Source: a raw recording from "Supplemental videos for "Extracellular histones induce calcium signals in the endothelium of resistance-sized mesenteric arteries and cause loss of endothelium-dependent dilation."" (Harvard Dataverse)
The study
The authors image Ca2+ in the endothelium of small mesenteric arteries opened flat (en face). The deposit has five representative two-minute videos: mouse arteries given histones or the TRPV4 channel agonist GSK1016790A, each with or without prior cyclopiazonic acid (CPA), and one human artery given histones. No untreated control was deposited.

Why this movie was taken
It is the histone condition with intracellular Ca2+ stores targeted beforehand. A live third-order mesenteric artery from a Cx40-GCaMP-GR mouse had 20 min in 30 µM CPA, a SERCA inhibitor used to deplete the stores, and is filmed in the presence of 10 µg/ml histones; when histones were added is unknown. Green is endothelial GCaMP (brighter when Ca2+ rises), red is Ca2+-insensitive mCherry, yellow is their overlap. Single view, 186 frames about 0.65 s apart, 0 to about 120 s; µm per pixel unknown. The source is compressed video with 10 images averaged per frame and intensities adjusted for viewing; here pairs of frames were averaged, so very brief events may be blurred, and brightness cannot be compared between movies.

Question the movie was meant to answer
After CPA treatment and with histones present, does endothelial Ca2+ change during the recording, and if so in which cells, where within them and with what timing?

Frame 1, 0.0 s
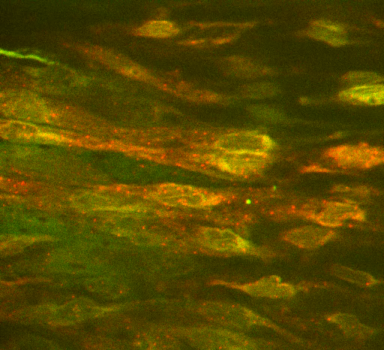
The endothelium is the single cell layer lining this small artery, and its Ca2+ helps set vessel tone. A rise normally opens K+ channels and drives nitric oxide production, relaxing the underlying smooth muscle. Ca2+ comes either from the endoplasmic reticulum, through IP3 receptors, or from outside, through channels such as TRPV4; SERCA refills the store. With SERCA blocked by CPA, leak should have emptied the store, so a response to histones would point towards Ca2+ entry. CPA alone, however, raises resting Ca2+ in mesenteric endothelium (PMC6692577), and store depletion can itself open entry channels. No CPA-only movie is available for comparison.

The endothelial cells lie roughly parallel, presumably along the former flow axis, with thin tapering bodies and thicker oval regions that are probably perinuclear. GCaMP and mCherry overlap in most cells, but their balance varies: some cells are GCaMP-rich, while one near the right edge is mCherry-dominated. This could reflect different resting Ca2+ or uneven sensor maturation. The mCherry-rich puncta are probably reporter held in lysosomes. The diffuse GCaMP-channel haze with small dark gaps could be thin endothelial cytoplasm, autofluorescent internal elastic lamina with its fenestrations, or both; the bright strand at the left edge could be a fibre or a high-Ca2+ cell margin. One frame cannot separate steady Ca2+ from an ongoing event.

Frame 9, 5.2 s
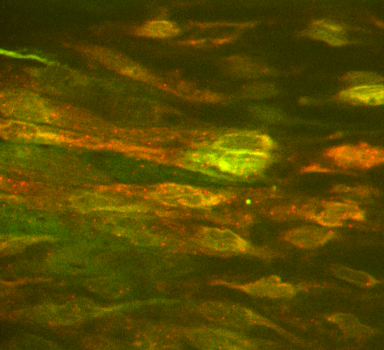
One endothelial cell in the central pair raises its Ca2+ within about a second, then holds it. GCaMP first brightens between 0.6 and 1.3 s at one side of the cell's thick, probably perinuclear region and spreads across most of that region by about 2.6 s. The adjoining taper follows about a second behind the thick region, from about 1.9 s, and all parts are still high at 5.2 s. The mCherry puncta stay in place, so movement or refocusing is an unlikely cause.

The localized start fits clustered entry sites, through TRPV4, another channel or membrane disturbed by histones, with Ca2+ then diffusing inward. TRPV4-dependent events in mouse carotid endothelium are mostly small and shorter than about 3.5 s (PMC7139994), so this plateau probably reflects repeated or sustained entry, with clearance slowed because SERCA is blocked. Release from an incompletely emptied store remains possible.

Most neighbours stay unchanged, arguing against a coordinated wave. A thin process of a cell in the lower left brightens modestly from about 3 s, while the tapered end of a cell below the pair dims, perhaps finishing an earlier rise.

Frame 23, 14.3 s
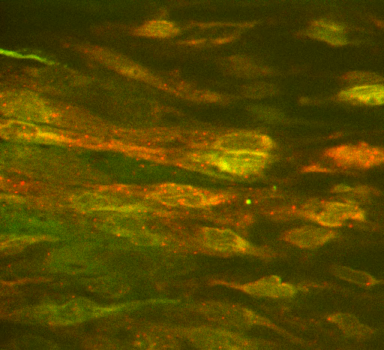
The responding cell in the central pair is now clearing its Ca2+, so its rise was a transient with a fast onset and slow recovery. GCaMP stays near its peak until about 6.5 s, then falls gradually in the thick region and adjoining taper. The mCherry puncta keep their positions. With SERCA blocked, this recovery probably depends on plasma-membrane Ca2+ pumps, perhaps helped by mitochondrial uptake, once entry has slowed or stopped. The patch still bright at 14.3 s could mark lingering entry near the starting site, or simply thicker cytoplasm.

The cell in the lower left is still building its response. Its thin process brightened earlier, and from about 8 s GCaMP also climbs through the body, without an abrupt jump. Ca2+ may be spreading from the process, or entry may be increasing across the cell. The two responses are separated in both place and time, and most cells between them stay steady, favouring cell-by-cell activation over a travelling wave.

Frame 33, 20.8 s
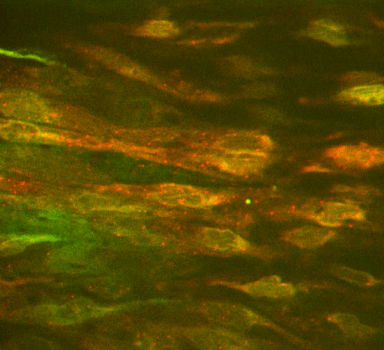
Another endothelial cell, or closely apposed cells, at the left edge has started a Ca2+ rise, while the two earlier responders recover. After little change until 18.8 s, GCaMP climbs at 19.5 s, most strongly at the inward tip of a tapered process and more weakly in the broad, thin area beside it. By 20.8 s the rise has enlarged in that area and is reaching the process's thicker end at the edge, with no matching mCherry increase. This order places the source within view, near the tip and the adjoining thin cytoplasm. The haze here is therefore at least partly Ca2+-responsive GCaMP in thin cytoplasm, and the persistent dark gaps may be where cytoplasm is thin or absent.

Spread across so much of the area in about 2 s suggests entry at several sites or regenerative release from a residual store; diffusion from one channel cluster seems less likely, though scale and cell borders are uncertain.

A second, small event comes and goes on the right. Thin cytoplasm between the mCherry-dominated cell and the cell below it gains about 20% in GCaMP by 15-16 s and is nearly back by 20.8 s, while both neighbours stay quiet.

The central cell has fallen below its level at the start of the movie, so it was probably already raised then, and the lower-left cell is dimming slightly. Clearance therefore works without normal SERCA activity. Most other cells stay steady, so activation remains asynchronous.

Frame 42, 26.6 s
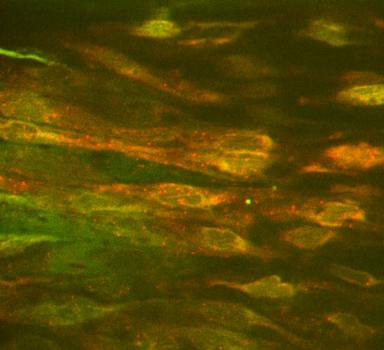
The rise at the left edge spreads a little further and then clears, while a distant cell starts its own. From 20.8 to about 22.7 s, GCaMP brightens outward through the thin cytoplasm, toward the cells on the right and up to the margin nearest the central cells. The area first activated is already fading by 23.4 s and is much dimmer by 26.6 s, though that margin remains raised. This staggered order fits a short-range spread of Ca2+, either within one broad cell or into a neighbour through gap junctions; the borders do not settle which. Recovery looks faster than in the central cell, probably because thin cytoplasm gives plasma-membrane pumps more surface per volume.

The cell near the top edge raises its Ca2+ gradually from about 23 s, across its thick region and the short extension above it, without a matching mCherry rise. Cells between the two sites stay steady, so spread is local and this activation is probably independent. The lower-left cell keeps recovering.

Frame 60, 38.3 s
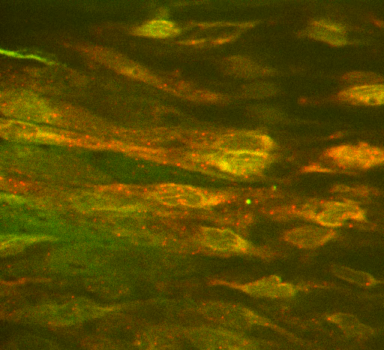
A cell in the central pair raises its Ca2+ again, probably the same one that fired at the start, but with different kinetics. GCaMP in its thick region climbs gradually through the interval, having just turned upward from its low, reaches a first plateau by about 32 s and is still raised at 38.3 s, while the mCherry puncta hold their positions. This ramp of several seconds contrasts with the first rise, which was nearly complete in two. If it is the same cell, its entry pathway was neither exhausted nor permanently inactivated; a slow ramp fits weak entry slightly exceeding extrusion better than an abrupt release. Renewed entry explains this more readily than a store that should not refill with SERCA blocked, although incomplete block could allow another release. The partner cell rises about half as much over the same period, so some transfer across their border, or light from the overlapping cell, is possible.

Elsewhere, clearance dominates. The thin cytoplasm at the left edge fades slowly, with a tail longer than its first drop suggested, and the lower-left cell keeps dimming. The GCaMP-rich cell at the right edge also keeps losing GCaMP relative to mCherry, so at least part of its initial brightness was elevated Ca2+, not just sensor level. The cell near the top edge stays raised, with little further change.

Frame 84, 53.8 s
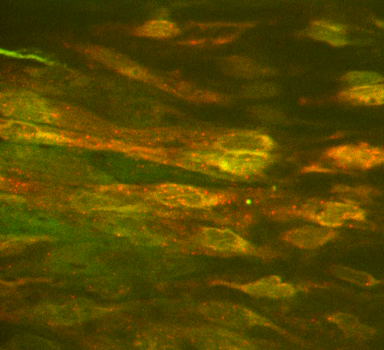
A new group of endothelial cells near the upper right edge raises its Ca2+ late in this interval, while most earlier responders recover. After little change until about 48.6 s, GCaMP gains on mCherry by about 50 s in the cell just above the GCaMP-rich right-edge cell and in a cell margin in the corner, and modestly in the cell nearest the top right. The corner margin is strongest at about 52.5-53 s, and the cell above the GCaMP-rich one about a second later. Near-simultaneous onset suggests a shared stimulus or a source out of view, or local coupling, perhaps through gap junctions; no front is resolved between them.

The cell near the top edge starts to clear by about 40 s and has lost half of its rise by about 46 s, so it stayed above half-height for over 20 s. The neighbouring thin processes lose GCaMP too. The left-edge thin cytoplasm and lower-left cell keep fading.

The lower central cell instead climbs to its maximum at about 42 s and stays raised, brightest at one side of its thick region, where its first response began. Over 20 s of elevation probably needs continuing entry as pumps extrude Ca2+, though slow extrusion may contribute.

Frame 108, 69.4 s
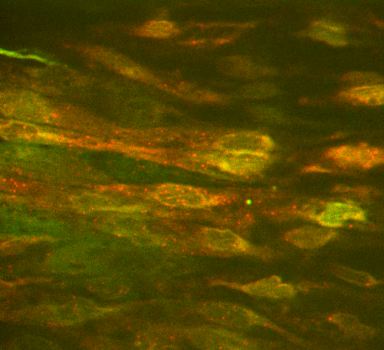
Another endothelial cell, at lower right, starts a strong Ca2+ rise late in this interval. It is steady through about 66 s. At 66.8 s GCaMP brightens first near the middle of its thick, probably perinuclear region; it covers most of that region within a further second and is close to its plateau by 69.4 s. The mCherry puncta hold their positions, and the long process remains mCherry-dominated, so the signal has not clearly spread along the cell. This again fits clustered entry, although release from a residual store could also start locally. The cell just below has gained at most slightly on the facing side, which light from its bright neighbour could explain, so close apposition alone has not yet produced a clear response there.

The upper-right group has recovered: the cell above the GCaMP-rich one, the corner margin and the cell nearest the top right are all back near their earlier levels by about 62 s. Their recoveries were as closely timed as their onsets, which strengthens the case for a shared trigger or coupling. The lower central cell dims only slowly.

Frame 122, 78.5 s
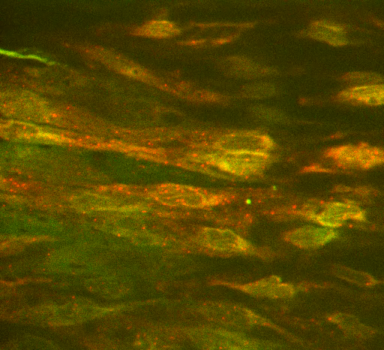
The cell just below the latest responder now raises its Ca2+ too, in two steps. Its GCaMP first climbs slowly from about 71 s, more at the end facing the cell above, and levels off at 74-77 s. At 78.5 s that same end jumps within one 0.65 s step, while the opposite end has not yet moved. The upper cell holds its peak until about 75 s, then clears without losing its shape or shifting its puncta.

The delay, the slow first step and the position of the jump fit Ca2+ or IP3 crossing gap junctions at the shared border and then triggering the lower cell's own source. IP3 would need some residual store to release from, so local entry in the lower cell, activated independently, is at least as plausible with SERCA blocked. Light from the bright upper cell could also contribute to the slow step, but not to the abrupt one, which occurs while that cell is dimming.

A separate cell at the bottom edge raises its Ca2+ from about 70.5 s, peaks at about 75 s and is already fading by 78.5 s. The thin cytoplasm above the lower-right pair rises weakly as well, peaking near 75 s. The lower central cell remains raised, and the thin cytoplasm at the left edge fades only slightly. Activity therefore stays confined to small, asynchronous groups.

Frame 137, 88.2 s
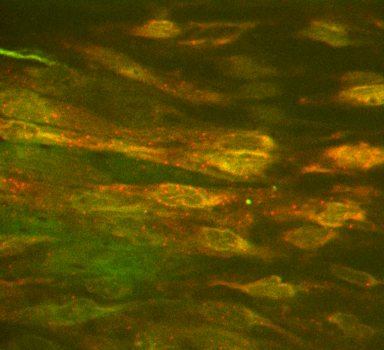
The later responder in the lower-right pair completes its Ca2+ transient. GCaMP sweeps from the end facing its upper neighbour to the opposite end in about 3 s, filling the cell by 81.7 s, then falls until mCherry dominates again by 88.2 s. The upper cell was already past its peak, yet the lower cell's GCaMP-to-mCherry balance overtakes it, so passive Ca2+ transfer alone seems unlikely; the lower cell probably added Ca2+ through its own entry sites or a residual store. As it peaks, the upper cell brightens a second time, most at the side facing it and slightly, about a second later, at its far side. Some Ca2+ may be crossing back, although light from the brighter neighbour could add to the near-side signal. The lower cell clears within about 7 s, much faster than the lower central cell, so that cell's long elevation probably reflects continuing entry more than CPA-slowed clearance alone.

A new rise starts in thin endothelial cytoplasm at lower left. GCaMP changes little there until 86.9 s, then brightens over a broad, diffuse patch by 88.2 s, without a matching mCherry change. Two slower rises are also under way. The lower-left cell, which responded early in the movie, is gaining GCaMP gradually again. The inner tapered stretch of a long cell that runs in from the left edge toward the central pair climbs from about 82 s. Most other cells stay steady.

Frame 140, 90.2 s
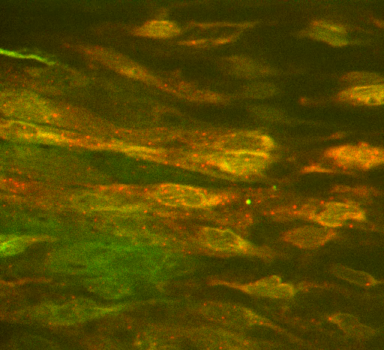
A second endothelial structure, at the left edge beside the active thin cytoplasm, switches on abruptly while the first rise is still spreading outward. It is the same tapered process that was raised in the earlier left-edge event, but it now starts elsewhere. Its GCaMP is nearly unchanged through 89.5 s, then jumps across the visible thick end by 90.2 s, whereas the earlier rise began at the inward tip. The taper stays mCherry-dominated, so Ca2+ is still confined. An onset within about 0.7 s fits a burst of channel opening or residual-store release. It may also have begun out of view and just arrived.

In the thin cytoplasm, the centre levels off by 88.9 s, but the upper margin and the side toward the central cells keep gaining GCaMP through 90.2 s, as does the oval, probably perinuclear area at its lower side. A flat centre with climbing margins fits Ca2+ diffusing outward from a source that roughly keeps pace with loss.

The left-edge cell fires about two seconds after this patch, but the darker strip between them shows no front. Coupling is possible; independent activation is at least as likely. The inner taper of the long cell running toward the central pair keeps brightening slowly on its own. Most other cells stay steady.

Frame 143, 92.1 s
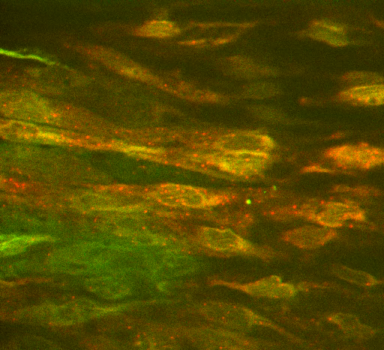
The left-edge endothelial cell now fills with Ca2+ along its length. The signal brightens in the thick end by 90.8 s while entering the base of the mCherry-dominated taper, and GCaMP reaches most of the way to the tip by 91.5-92.1 s. This order places the source in the thick end or out of view, with Ca2+ diffusing outward or further channels being recruited along the way. The thick end stays bright as the taper fills, so supply probably still roughly matches extrusion and dilution. Entry or residual-store release could provide it.

The thin cytoplasm stays raised but its signal evens out: the brightest central part levels off while GCaMP creeps further toward the central cells. Thin cytoplasm just below the left-edge cell also gains GCaMP, perhaps through local coupling, though no front links the two sites.

Away from this group, the inner taper of the long cell running toward the central pair continues its slow rise, so its GCaMP is now clearly raised while the rest of that cell has changed little. A confined rise lasting many seconds suggests weak, sustained entry in a narrow process, from which Ca2+ escapes slowly. Most other cells stay steady.

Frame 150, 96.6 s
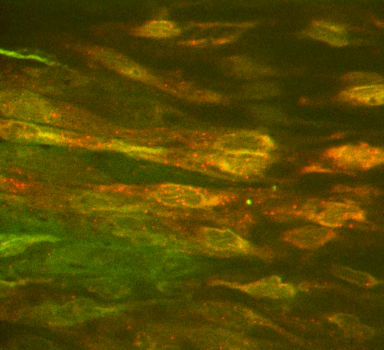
The left-edge endothelial cell finishes filling and begins to clear, while another thin process below it switches on. GCaMP reaches the tip of the cell's taper by about 92.8-93.4 s; the thick end then dims gradually through 96.6 s, while the taper stays raised. This fits supply at or near the thick end falling below extrusion as Ca2+ already in the taper lingers, though some entry there could continue.

The thin cytoplasm to its right fades unevenly. Its centre and the oval, probably perinuclear area at its lower side lose GCaMP, but the part nearest the central cells, reached last, holds its level or still gains a little. Without normal SERCA uptake, the decline probably reflects plasma-membrane pumps outpacing reduced entry, while Ca2+ continues to move outward.

The process below, mCherry-dominated at 92.1 s, gains GCaMP most at its edge-side end by about 94.7 s, and less farther inward. Its Ca2+ probably arrives from out of view. Three nearby structures have now activated within about 8 s, so a shared local trigger or coupling looks more likely than before, but no connecting front is visible.

The inner taper of the long cell running toward the central pair is now about a third brighter in GCaMP than before its rise, and weaker signal appears farther along toward that cell's left-edge end. Ca2+ is therefore probably creeping along the cell from a source in the taper, far more slowly than in the left-edge cell.

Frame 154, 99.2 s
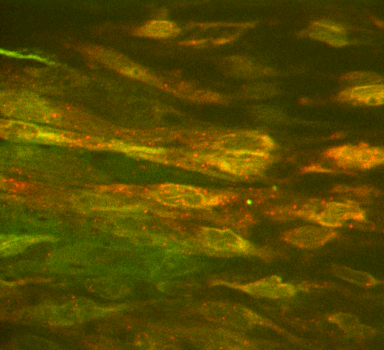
The recently activated structures at the left edge are clearing Ca2+. The left-edge cell loses GCaMP gradually along its length: its taper, still raised at 96.6 s, now fades with the thick end, and mCherry puncta show through more clearly by 97.9-99.2 s. Entry in the taper, if there was any, has therefore probably fallen below extrusion too.

The thin process below recovers sooner, with most of it close to mCherry dominance by about 98.6 s and some GCaMP left at its edge-side end. Its small volume probably helps plasma-membrane pumps clear it quickly, but a weaker or shorter Ca2+ supply would look the same.

The broad thin cytoplasm keeps fading on its edge side, while the part nearest the central cells barely changes. That part was reached last, so it may simply be later in its recovery, or may receive Ca2+ still moving outward.

Two other cells move the opposite way. The inner taper of the long cell running toward the central pair approaches its maximum, and the cell below the pair, which had dimmed at the start of the movie, slowly regains GCaMP. Activity is thus not limited to the left-edge cluster, but these rises are slow and separate, and the lower central cell changes little, so no wave recruits the wider layer.

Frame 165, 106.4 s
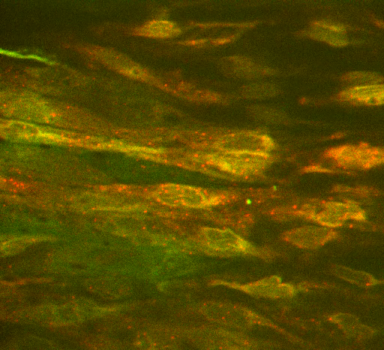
The cluster at the left edge keeps clearing Ca2+ without a clear new rise, so this burst of activity ends without recruiting the wider layer. The left-edge cell loses most of its remaining GCaMP excess by about 102-104 s and then changes slowly; its outline and mCherry puncta persist, so the cell is still in place. The thin process below is mCherry-dominated again.

The broad thin cytoplasm fades unevenly. Its edge-side part and the oval, probably perinuclear area below lose GCaMP, while the part nearest the lower central cells stays raised. That part was among the last reached, so it may simply be later in its recovery, although weak continuing entry there is possible.

In the long cell running toward the central pair, Ca2+ redistributes. GCaMP in its inner taper peaks at about 101 s and begins to fall, while the stretch nearer its oval, probably perinuclear region at the left edge continues to gain. A peak that arrives later with distance from the taper fits slow diffusion or weak local recruitment along one cell, rather than a fast regenerative wave.

The cell below the pair stays raised after its slow rise, and the lower central cell barely changes. Their steadiness fits extrusion balancing entry, but GCaMP alone cannot distinguish this from little flux in either direction.

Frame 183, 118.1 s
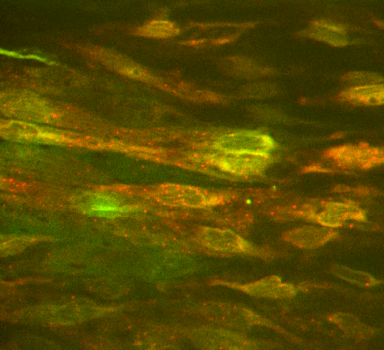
Two endothelial sites raise their Ca2+, with different spread. The upper cell of the central pair is unchanged through 112.2 s. At 112.9 s GCaMP jumps at its blunt end, the end away from the taper, and runs around the thick, probably perinuclear region to the opposite side by about 115 s; it then eases only partly by 118.1 s. The lower cell had already begun a slow gain before this, and gains faster once its partner fires, first near their shared border. Some Ca2+ or IP3 may therefore be crossing, although overlapping cell edges could look similar, and the earlier gain needs a source of its own.

From 117.4 s, thin cytoplasm beside the mCherry-rich cell produces a very confined event: a bright streak, within a small halo by 118.1 s, with no matching mCherry change. The pre-existing streak is probably thicker cytoplasm or a cell margin. This fits Ca2+ spreading from a local channel cluster, but a puff from residual store would look alike.

The inner taper of the long cell running toward the pair keeps clearing, while that cell's left-edge end passes its later maximum at about 111 s. The thin lower-left cytoplasm keeps fading, including its late-reached part, which supports delayed recovery there. Most other cells stay steady, so activation remains asynchronous to the end.

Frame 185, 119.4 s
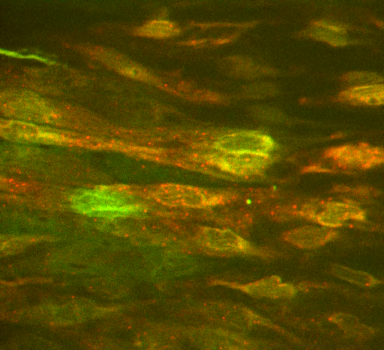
The Ca2+ rise beside the mCherry-rich cell spreads from its streak through an oval, probably perinuclear region in about 1.3 s, so what began as a confined spot becomes a broader cellular rise. GCaMP expands first toward the cell's edge-side end and upper margin, then fills most of the oval by 119.4 s, while the streak lengthens. The streak's core also keeps brightening, steeply at first and then approaching a plateau. mCherry does not change to match.

A core that stays high while the bright area grows fits Ca2+ diffusing from a local source that is still supplying it, perhaps a cluster of entry channels. A levelling core need not mean that supply is easing, because the sensor or the display may be near its limit there. Residual-store release could also help fill the oval.

The thick region of the mCherry-rich neighbour stays essentially unchanged, so little Ca2+ has crossed to it yet. Both central cells remain raised, easing only slightly. Activation is still local and asynchronous; without a CPA-only control, histones cannot be assigned as its cause.

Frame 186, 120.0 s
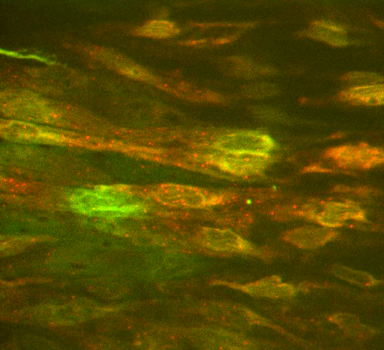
The newest responder, beside the mCherry-rich cell, is still filling with Ca2+ as the movie ends. Within the last 0.65 s GCaMP rises clearly along the upper margin of its oval, probably perinuclear region, at both ends and in the thin cytoplasm just below, while the oval's interior gains only slightly and the streak remains brightest. The fast central filling has therefore given way to outward spread, which fits diffusion into other parts of the cell with supply still at least matching extrusion. The upper margin carries mCherry-rich puncta, so it could instead be a process of a neighbour lying over the oval. A single step cannot show whether entry or residual-store release continues. The neighbour's thick region still does not respond, and the central pair stays raised.

Over the two minutes, endothelial Ca2+ does change after CPA. Single cells or small groups rise at different times, several from one side or end, and clear over seconds to tens of seconds. This favours Ca2+ entry, but neither TRPV4 nor histones can be identified as the cause here.

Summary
Endothelial Ca2+ reflects a balance between entry or store release and clearance, and helps set artery tone. With SERCA targeted by CPA, recovery probably relies on plasma-membrane pumps. Ca2+ rose asynchronously in single cells or small groups while most cells stayed steady. The lower central cell rose abruptly at 0.6-3 s and then, probably the same cell, ramped up again slowly from about 24 s. Left-edge cytoplasm and its bordering process rose from 19.5 s and were clearing by 26.6 s; a cell near the top edge rose from 23 s. Upper-right cells followed at about 50 s and recovered together by 62 s. A lower-right pair fired at 66.8 s and, after a slow first step, 78.5 s; a bottom-edge cell peaked at 75 s between them. Left-side cytoplasm and nearby processes were active from 88 to 97 s. The inner taper of a long cell rose slowly from about 82 s, peaked at 101 s, and its left-edge end peaked about 10 s later. The upper central cell fired at 112.9 s from its blunt end. At 117-120 s a streak grew to fill an oval, probably perinuclear region. No wave crossed the layer.

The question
Partly answered. Endothelial Ca2+ changes while mCherry does not change to match, and the timing and location of the strong events are clear. Onsets took under a second to many seconds, and many were local before filling a cell. Cell borders in thin cytoplasm, and sources at the movie's edge, remain uncertain. The cause is not shown: the time of histone addition is unknown, store depletion was not verified, CPA alone raises resting endothelial Ca2+ (PMC6692577), and there is no CPA-only control. Entry is favoured, but residual release is not excluded. In other work, histone-evoked Ca2+ events needed external Ca2+, and in cultured HEK cells persisted without the store-operated ORAI channels (PMC12338662); the entry route is unsettled, so TRPV4 should not be assumed.

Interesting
1. A left-edge process responds twice in opposite directions: from its inward tip to its thick end at 19.5-22 s, and from its thick end to its tip at 90-93 s. One cell may therefore have several separate entry sites. Moderate confidence in the reversal, because thin cytoplasm overlaps the tip; low in mechanism. Test: longer recordings, Ca2+-free bath, then channel staining of the same cells.

2. Kinetics differ greatly. A lower-right cell clears in about 7 s, the lower central cell stays raised for over 20 s, and the long cell's taper takes about 20 s to rise, with its signal creeping along the cell. Entry duration, pump activity or cell thickness could differ; in mesenteric endothelium CPA also slows TRPV4-evoked waves (PMC6692577). High confidence in the difference, low in its cause. Test: remove external Ca2+ at the peak and compare decay rates, with and without pump inhibition.

3. The lower-right pair may exchange signals. The lower cell rises weakly, then fires from the end facing its neighbour, and the neighbour brightens again as it peaks. Yet other rises stop near apparent borders. Low to moderate confidence, because light from a bright neighbour can mimic transfer. Test: stain borders, inject a junction-permeant dye, and uncage Ca2+ or IP3 in one cell with and without junction blockers.

